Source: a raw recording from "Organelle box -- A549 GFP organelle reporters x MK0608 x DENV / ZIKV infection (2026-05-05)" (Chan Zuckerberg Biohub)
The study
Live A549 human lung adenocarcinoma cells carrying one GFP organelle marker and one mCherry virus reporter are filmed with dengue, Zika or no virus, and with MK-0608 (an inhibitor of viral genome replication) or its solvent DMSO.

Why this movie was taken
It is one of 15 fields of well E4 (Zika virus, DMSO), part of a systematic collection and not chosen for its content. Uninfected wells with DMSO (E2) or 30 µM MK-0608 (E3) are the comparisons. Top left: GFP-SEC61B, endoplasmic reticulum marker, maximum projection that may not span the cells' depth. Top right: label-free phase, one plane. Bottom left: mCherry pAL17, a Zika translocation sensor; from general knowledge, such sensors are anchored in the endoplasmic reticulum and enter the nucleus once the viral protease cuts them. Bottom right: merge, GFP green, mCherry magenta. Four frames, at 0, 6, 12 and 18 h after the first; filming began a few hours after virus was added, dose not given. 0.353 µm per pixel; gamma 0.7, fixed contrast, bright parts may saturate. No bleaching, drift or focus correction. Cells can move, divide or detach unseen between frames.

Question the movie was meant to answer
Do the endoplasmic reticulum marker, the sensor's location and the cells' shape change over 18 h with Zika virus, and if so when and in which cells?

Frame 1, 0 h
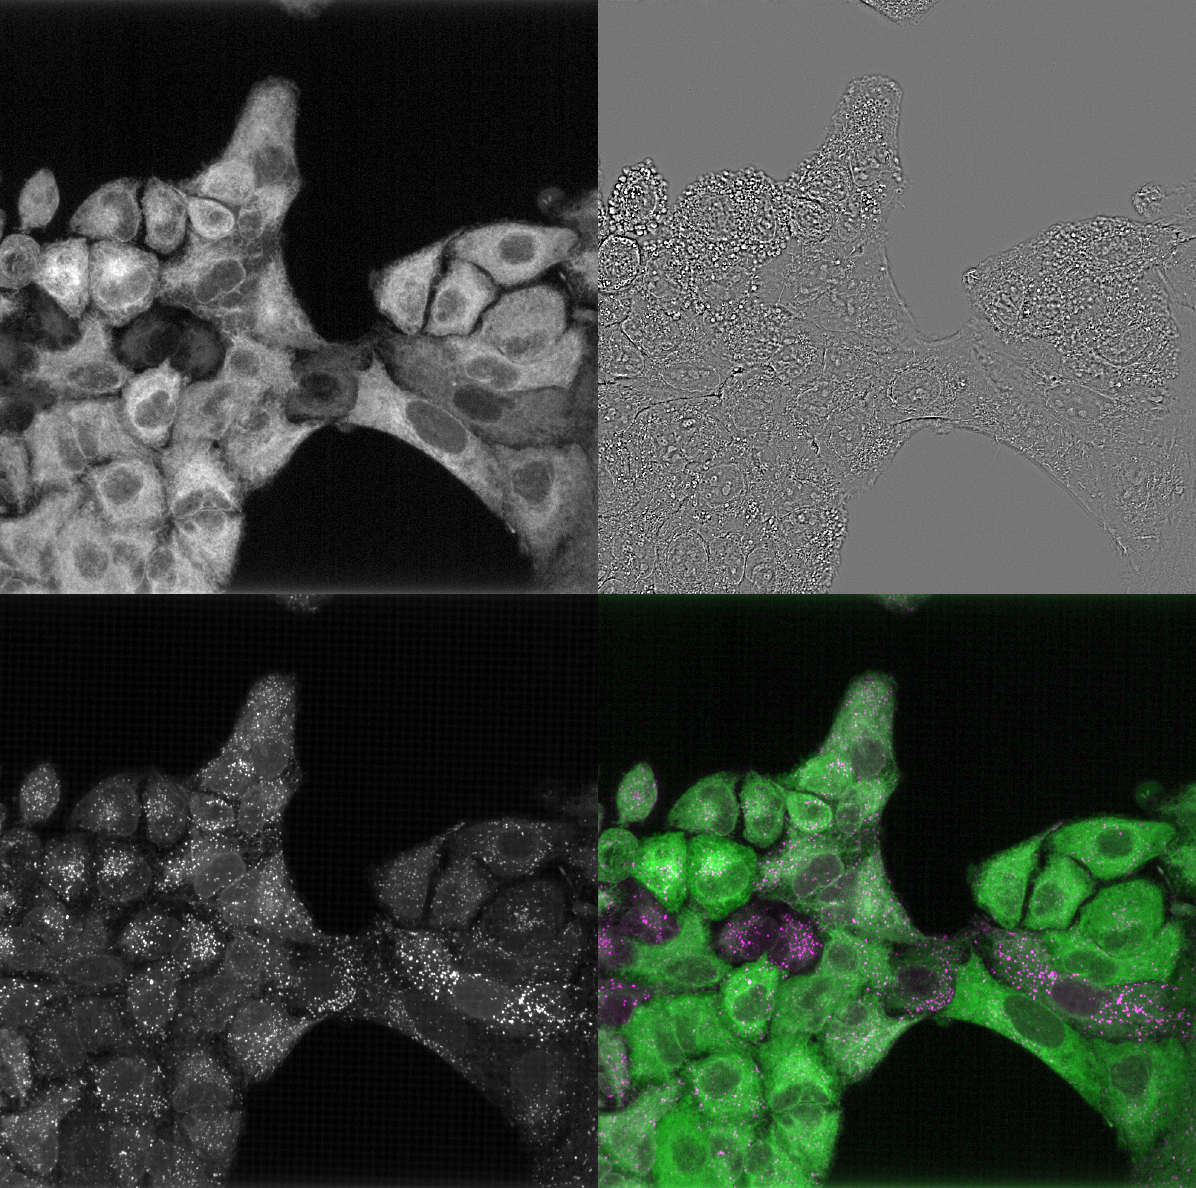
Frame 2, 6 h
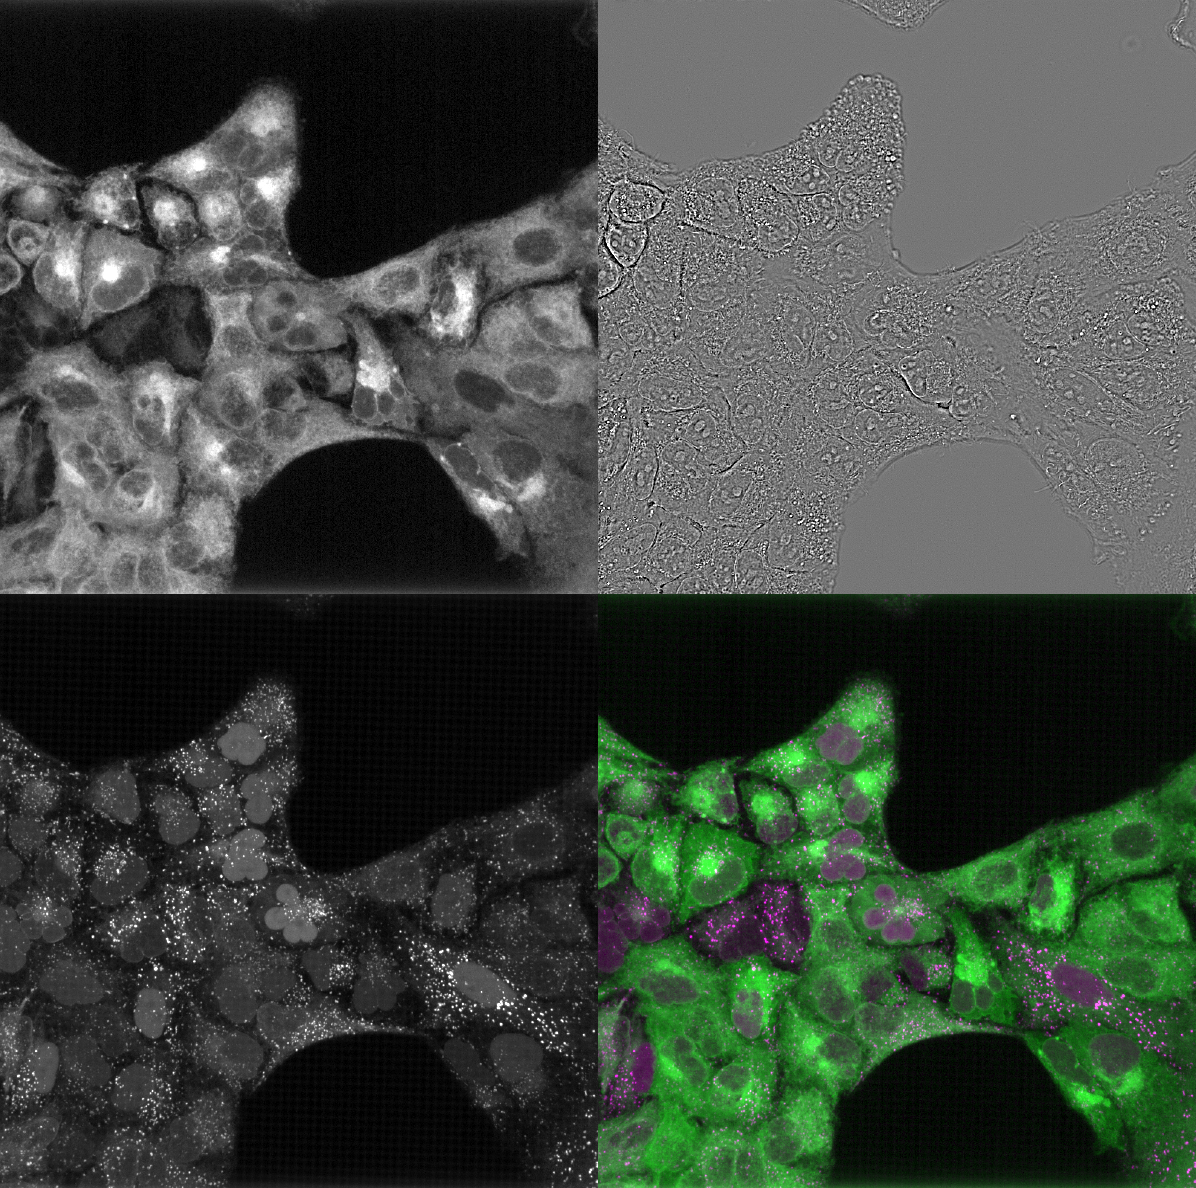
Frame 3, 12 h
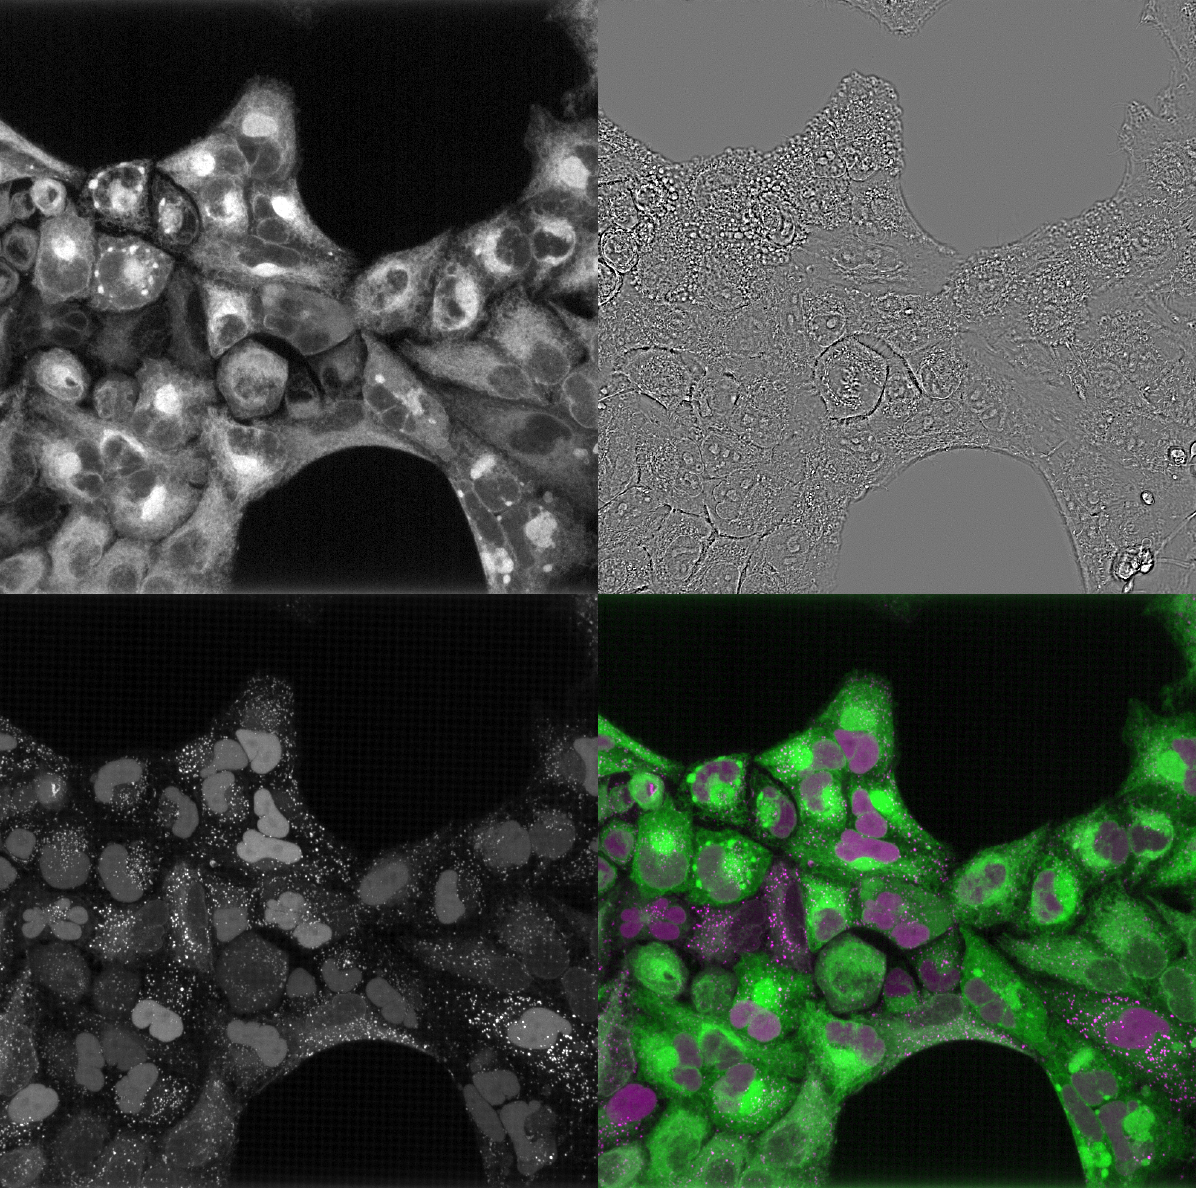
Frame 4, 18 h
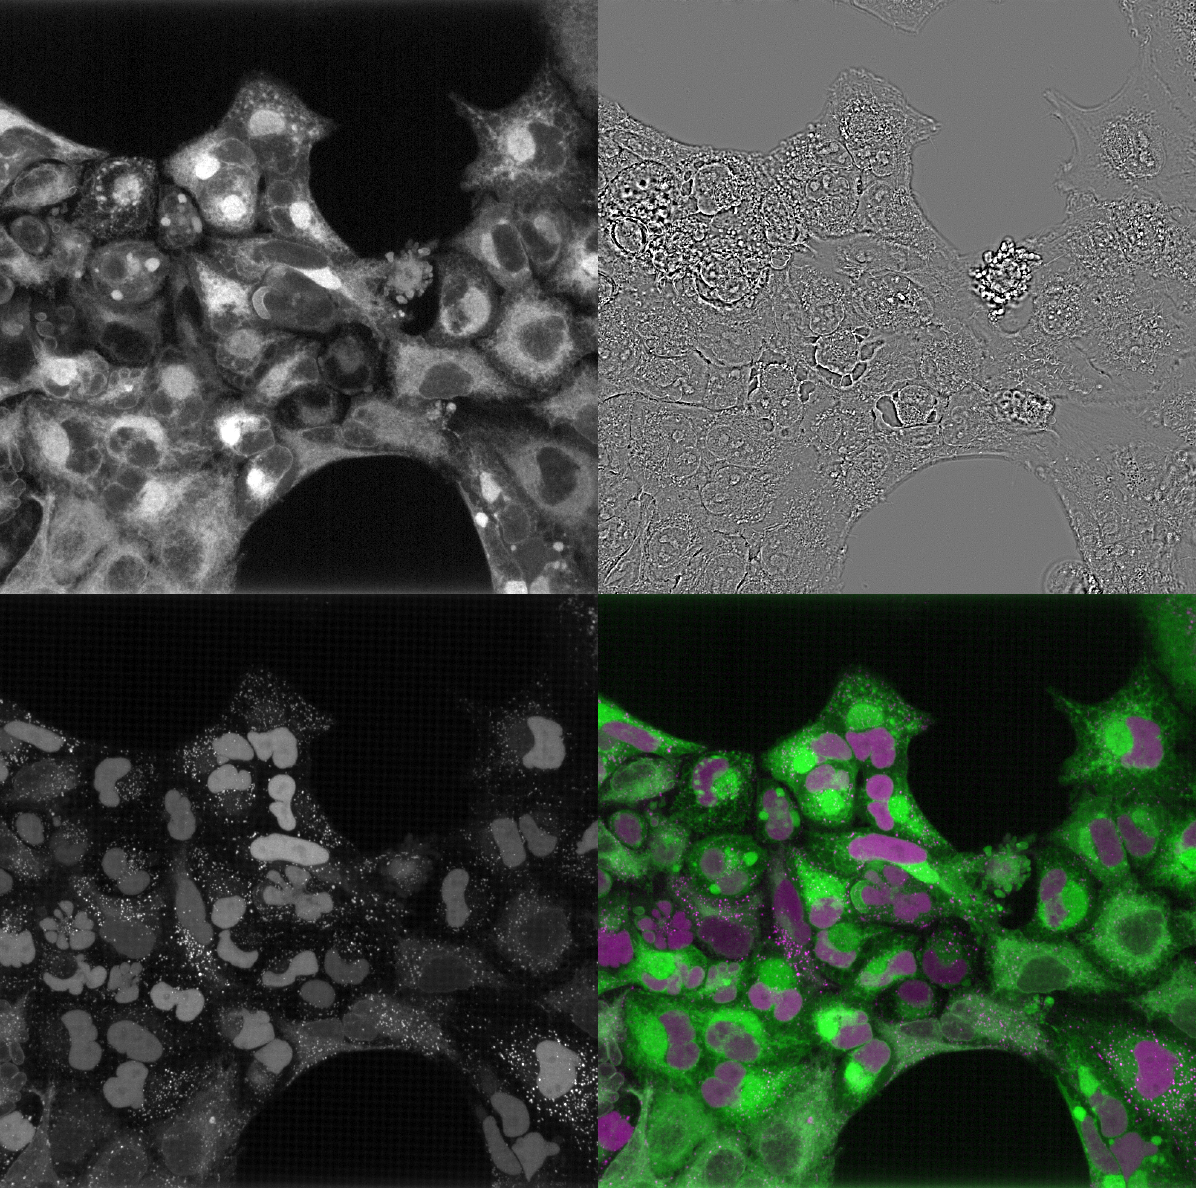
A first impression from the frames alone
A compact ER mass seems to be replaced by peripheral globules, which then become fewer and larger. Seen: a cell in nearly the same place has diffuse juxtanuclear SEC61B at 0 h, one compact focus at 6 h, a ring of many peripheral globules without an obvious dominant mass at 12 h, and a few large globules at 18 h. Known: in other cells Zika replication compartments are described as scattered clusters that merge and move toward the nucleus. This cell would run partly the other way. Inference: the mass may have fragmented, dissolved and re-formed, or been pulled apart when microtubule transport failed; the later enlargement could be fusion or ripening. Cell identity rests on position across 6 h gaps, so a neighbour may have replaced it.

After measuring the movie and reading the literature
ER globules appear beside a loosening central mass
In one Zika-treated lung cell, small bright blobs of endoplasmic reticulum appear around a central clump that loosens but stays visible, and six hours later a few bigger blobs dominate as the cell shrinks; of two neighbours, one loses its clump and one keeps it.

The tests that would decide this cannot be run on these data: there is no viral marker, z-stack, electron microscopy, minute-scale tracking or second infected well. What follows is what four projected frames show.

In the target cell the endoplasmic reticulum marker is diffuse at 0 h and forms a compact juxtanuclear focus of about 9.5 µm at 6 h. At 12 h eight or nine globules of 1-3 µm surround it, and at 18 h two globules of 4-5 µm dominate. The first reader's exception is wrong for this cell: a looser, dimmer mass is still the largest feature at 12 h and a remnant of nearly 7 µm remains at 18 h.

Neighbours are mixed. At 12 h a mass and globules coexist in 3 of 3 adjacent cells. By 18 h the mass survives in 2 of 3; the upper-right cell has lost it and holds only separate globules (largest component 10.3 to 3.8 µm). Globules end larger in 2 of 3; in the upper-left cell they look smaller and more numerous. So replacement may happen late in some cells, but it is not what the target shows at 12 h.

The target is probably infected: its nuclear sensor more than doubles by 12 h. At 18 h it is smaller, has half the projected SEC61B and a rounding outline, so deterioration may contribute. Identity across 6 h gaps is inferred.

Isolated globules rise in 4 of 4 Zika fields, all from one well, and in 0 of 2 uninfected fields. Normalising for cell area keeps this at three contrast cut-offs; at the strictest, E4_9 no longer exceeds the controls. One E4_5 cell shows many small globules beside a mass and then fewer, larger ones.

Projection could make a spread or out-of-range mass look looser or absent, and saturation hides its 6 h peak. Neither readily produces separate, sensor-poor globules, and drift and bleed-through are excluded as causes.

The best explanation is infection-associated ER remodelling, with membrane condensing centrally and in separate globules, some of which enlarge. What the globules are, and whether they merge, grow or draw on the mass, is untested. The nearest work opened, PMC10754076, follows Zika ER clusters that grow, merge and converge beside the nucleus; PMC8026990 shows GFP-Sec61β whorls under ER stress. What is left as possibly new is the late order: globules enlarging apart from a mass that loosens or, in one neighbour, disappears. I found no report of it in the passages read. No paper accompanies the record.

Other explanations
1. The mass disperses into globules (about 0.25). For: the target's mass dims as globules appear with projected GFP only about 11% lower; the upper-right neighbour's mass is gone at 18 h, leaving globules. Against: the mass remains in 2 of 3 adjacent cells; in E4_5 globules and a mass are first seen together. Intermediate states were not filmed.
2. ER-stress whorls or organised smooth ER, perhaps helped by the GFP tag (about 0.3 for the globules' nature; overlaps the best explanation). For: PMC8026990 shows GFP-Sec61β condensing into whorls under ER stress. Against: no ultrastructure here; tag alone is unlikely, as uninfected cells show no rise.
3. Dying-cell ER fragmentation as sole cause (about 0.2). For: smaller area, halved projected signal, rounding at 18 h; the upper neighbours also shrink. Against: in the target, globules are present at 12 h with near-normal area and signal.
4. Different cells at 6 and 12 h (about 0.1-0.15). For: nucleus rotated, 6 h gap. Against: pair order, left neighbour and nuclear shape agree.
5. Transport failure: untested. In PMC10754076 nocodazole did not alter compartment growth, merging or motion; in PMC13288479 short late nocodazole left West Nile clusters in place.
6. Artefact of saturation, drift or projection: below 0.05 for the globules; possible for the mass's apparent loosening or loss.

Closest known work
Nearest: PMC10754076 (opened in passages): live ZIKV imaging; multisite ER clusters grow, merge, fall in number and converge beside the nucleus. Same: small ER clusters become fewer and larger in live infected cells. Differs: there they converge into a main perinuclear mass; here globules are seen after a mass exists and the large late ones stay apart. Left as new: only that late order, in very few cells. No reverse step appeared in the passages read.
PMC8026990 (opened in passages): ER-stress whorls marked by GFP-Sec61β; precursor fusion is inferred there. Same marker; chemical stress, no Zika in the passages read.
PMC13288479 (opened in passages): ZIKV and West Nile replication vesicles cluster on one side of the nucleus in fixed A549 cells; no peripheral globules in the passages read.
PMC13517270 (opened in passages): ZIKV toroidal or spherical ER-recruiting compartment; isolated NS3 helicase domain gave fragmented, dispersed assemblies. Not a time course of one infected cell.
PMC9640912 (opened in passages): dengue ER-anchored reporter; nuclear translocation and ER expansion, not globules.
PMC7708840 (search abstract only) and PMC8699624 (search abstract only): tubular ER matrices; toroidal viroplasm and microtubules.

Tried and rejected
A first globule and mass counter printed nothing. A faster top-hat version scored ordinary ER texture and did not separate wells for globules; its globule counts were dropped as unspecific. Its mass counts rose in the Zika fields (11-16 to 31-44) and not consistently in the uninfected ones (19 to 20, 16 to 16). The isolation detector recovers the target's globules and separates the wells, but some hits lie on ER rims, debris or blebs, and E4_9 fails at cut-off 2.5. Top-hat per-cell counts include nuclear-rim pieces and were not used. In a check the E4_9 ellipse was misplaced and the E4_5 and upper-left ellipses cut off edge globules, so only mass sizes of the upper cells and target are used from it. Bleed-through, repeated frames and drift were rejected. My first draft said globules do not replace the mass; the upper-right neighbour narrows that to the target and the upper-left cell. Searches found no paper describing mass-to-globule reversal.

